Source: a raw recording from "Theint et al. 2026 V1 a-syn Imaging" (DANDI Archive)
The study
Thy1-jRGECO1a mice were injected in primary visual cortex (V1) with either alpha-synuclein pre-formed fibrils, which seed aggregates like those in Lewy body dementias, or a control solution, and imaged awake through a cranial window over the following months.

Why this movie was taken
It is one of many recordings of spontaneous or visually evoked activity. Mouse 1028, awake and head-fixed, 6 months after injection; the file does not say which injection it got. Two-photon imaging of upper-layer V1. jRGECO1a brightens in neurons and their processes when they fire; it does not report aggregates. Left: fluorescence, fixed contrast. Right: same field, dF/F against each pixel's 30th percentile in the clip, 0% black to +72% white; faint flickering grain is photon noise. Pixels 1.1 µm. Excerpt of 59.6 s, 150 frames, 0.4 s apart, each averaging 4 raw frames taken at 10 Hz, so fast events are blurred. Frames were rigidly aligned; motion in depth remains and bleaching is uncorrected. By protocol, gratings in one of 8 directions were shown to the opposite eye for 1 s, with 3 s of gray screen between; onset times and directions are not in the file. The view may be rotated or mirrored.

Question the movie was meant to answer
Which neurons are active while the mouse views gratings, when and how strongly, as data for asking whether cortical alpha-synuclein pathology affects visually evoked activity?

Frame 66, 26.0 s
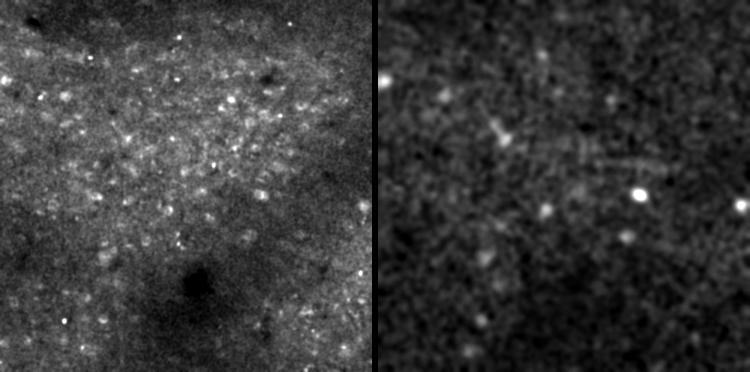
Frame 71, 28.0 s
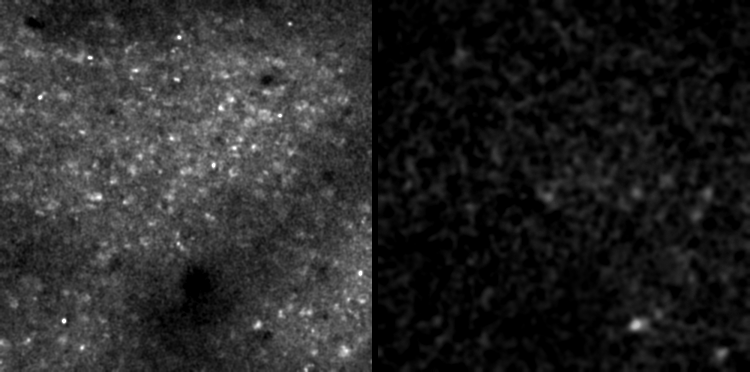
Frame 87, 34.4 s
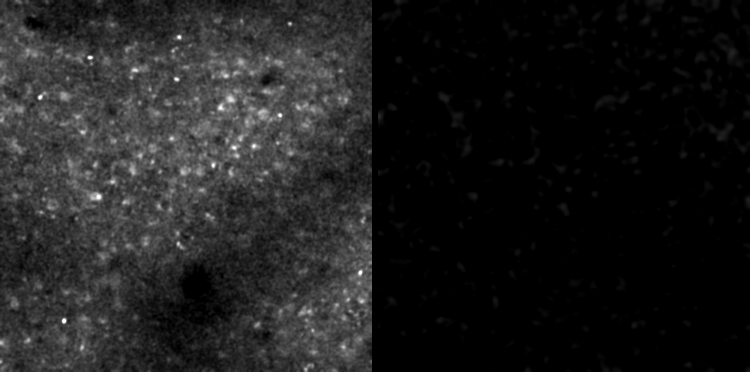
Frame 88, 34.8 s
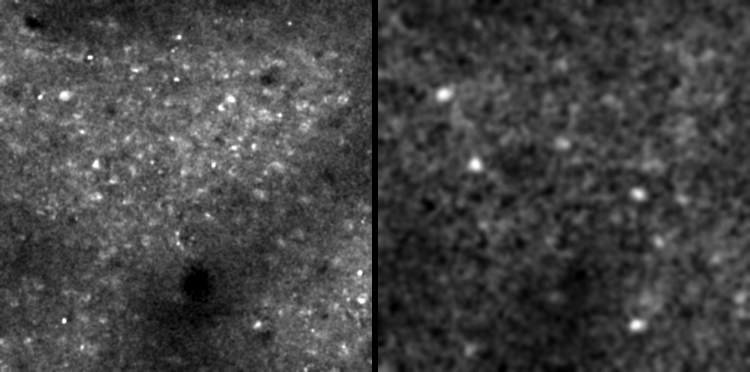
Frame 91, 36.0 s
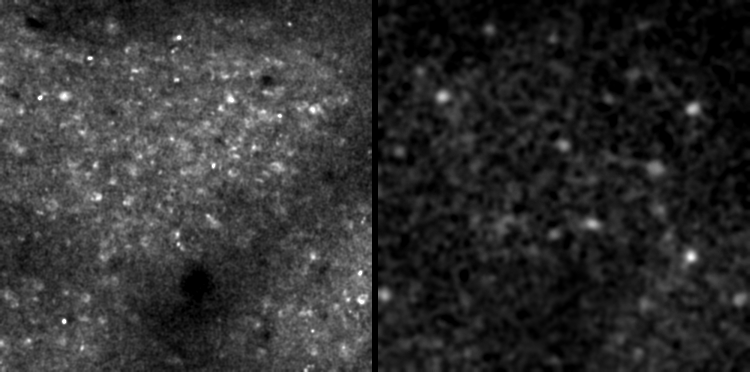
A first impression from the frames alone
A hub-like cell joins nearly every event after 26 s but few between about 5 and 25 s. The notes single out another neuron as the recurrent one, yet the same compact site here is raised at 26.0, 27.2, 30.4, 32.0, 34.8, 38.8, 42.4, 44.0, 45.6, 49.2, 50.4, 50.8 and, weakly, 59.6 s. It was also active at 0.0 and 2.8–3.6 s. Between 4.8 and 25.2 s it is absent from most frames shown, including the events at 7.6, 10.8, 15.2 and 18.4 s, with a weak signal at 11.6 s. Its amplitude varies greatly, so it is not a fixed bright object. Broad tuning, strong coupling to the local population or a slow change in excitability or brain state could explain this. Slow focus drift could also bring the soma into the plane.

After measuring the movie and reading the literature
One busy cell answers gratings after 26 seconds
One visual-cortex neuron was quiet for most of 20 seconds and then lit up in nine grating cycles in a row; the change is real but happened only once, its cause could not be tested, and comparable slow changes occurred in some other cells and mice.

The tests that would settle the cause cannot be run: grating directions, pupil, running and the rest of the 150 s recording are missing, and the injection is unknown. What follows is one cell, one episode.

The first reader saw a compact cell join nearly every event after 26 s but few between 5 and 25 s. The pixels agree. It rises 118% at 26.0 s while its surround rises 15%. It exceeds 4 noise SD in 4% of frames from 4.8 to 25.2 s and 30% afterwards, for any disc or ring tried. The frame at 59.6 s is weak, and brief rises at 6.0 and 12.0 s interrupt the gap.

The 'events' are mostly grating responses: population activity repeats at 4.00 s, the protocol's cycle. In windows at that cycle the cell is active in 9 of 9 from 26 s and 2 of 5 before (p=0.027); the next-longest run in 91 sites is five. Late activity is locked to the cycle (p=0.004), but random bouts would fill all nine generous windows in 8% of cases.

Processing is unlikely to have made it. Quiet brightness, mean images and steady puncta match between the periods, and no frames repeat. One baseline for the clip and averaging of four raw frames affect all times alike. Excerpting matters: 60 of 150 s can make ordinary slow alternation look like a switch.

A hub is not established, nor excluded. Population correlation is 0.47, rank 4 of 91, and 0.32, still rank 4, after the mean cycle is removed. In the black-screen clip of the same field, the same cell is rank 4 of 107 in activity but correlates -0.08. There it is near silent for 15 s and then bursts to 137%, without a 4 s lock: its clustering does not need gratings.

The switch is modest statistically: p=0.02-0.03 uncorrected, and 0.28 by trial peaks. Of 40 busy cells in five movies, 8 gave p<0.05, where 2 are expected; both other mice contributed, the black-screen clip none. In this clip another cell fades near 13 s (p=0.002). Such changes are not rare here.

I favour (55%) an intermittently active neuron with higher excitability or state-dependent gain after 25 s; a favourable direction order (25%) is the main rival. Both causes are inferred. The nearest opened paper, PMC5955581, already reports highly variable single-trial grating responses in mouse V1; only this cell's clustering in time is left as new. The source paper could not be opened.

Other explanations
1. Direction order with tuning (about 25%). For: directions unknown; missing windows are the consecutive 14, 18 and 22 s ones. Against: 9 consecutive cycles of 8 directions would include at least 5 directions if shuffled in blocks (assumption). Recovering the order from population vectors failed (lag 8 r=-0.07), which does not exclude this.
2. Chance clustering in a variable cell, chosen as the most striking of 91 (about 12%). For: the p values above. Against: rank 1 in activity and late-early rise.
3. Hub, i.e. coupling to local population beyond gratings (about 5% as main cause). For: correlation 0.47, rank 4 of 91, 2nd late; after removing the mean 4 s cycle it is still 0.32, rank 4 of 91, and 0.41 late. Removing the mean cycle does not remove trial-specific drive, so common input remains possible. Against: -0.08 under black screen, zero lag. It would not by itself explain the gap, because population events continued.
4. Focus drift (under 3%). Quiet brightness of the site 169.3 early, 167.8 late, ring 160.2, 158.3; early and late mean images r=0.986; puncta contrast steady, r=-0.22 with the site. Frame jitter was larger early (0.32 versus 0.20 px) but is unrelated to the site (r=-0.05).
5. Alpha-synuclein effect: untestable, injection unknown.

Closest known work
Nearest: PMC5955581 (passages opened): mouse V1 layer 2/3 with gratings; single-trial responses vary strongly even in tuned cells, with weak or absent responses to the preferred direction, and untuned cells co-vary with the population. Same: unreliable responses and population dependence. Left as new: only the clustering in time, a quiet block and then nine active cycles, in one cell and once.
PMC9481246 (passages opened): behavioural state changes V1 responses to repeats, mixed with stimulus drive independently across units. Differs: electrophysiology, movies, state measured.
PMC7224697 (passages opened): diverse population coupling; strongly coupled cells vary more in preference. Differs: longer times, statistical.
PMC6181368 (passages opened): Thy1-jRGECO1a V1 cells, half-decay 110-180 ms, 52% responsive to gratings; the signal is ordinary for the indicator.
PMC8643497 (passages opened): striatal fibrils raise S1 activity and synchrony during whisking; not comparable with one cell of unknown injection.
PMC8397766 (abstract in search only): grating responses stable across sessions.

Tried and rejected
- Direction order from population similarity: no lag from 1 to 12 had positive mean correlation.
- Other 1028 grating clip: different field (r=-0.04), cell not there.
- Focus, shift, jitter: no relation.
- Trial-peak split: p=0.28, against a sharp switch.
- My first argument that population coupling is only shared grating drive: weakened by residual coupling 0.32, rank 4 of 91.
- 9 of 9 as proof of reliability: weakened, random placement gives it in 8%.
- Alignment failed once on a software argument, redone in a check.

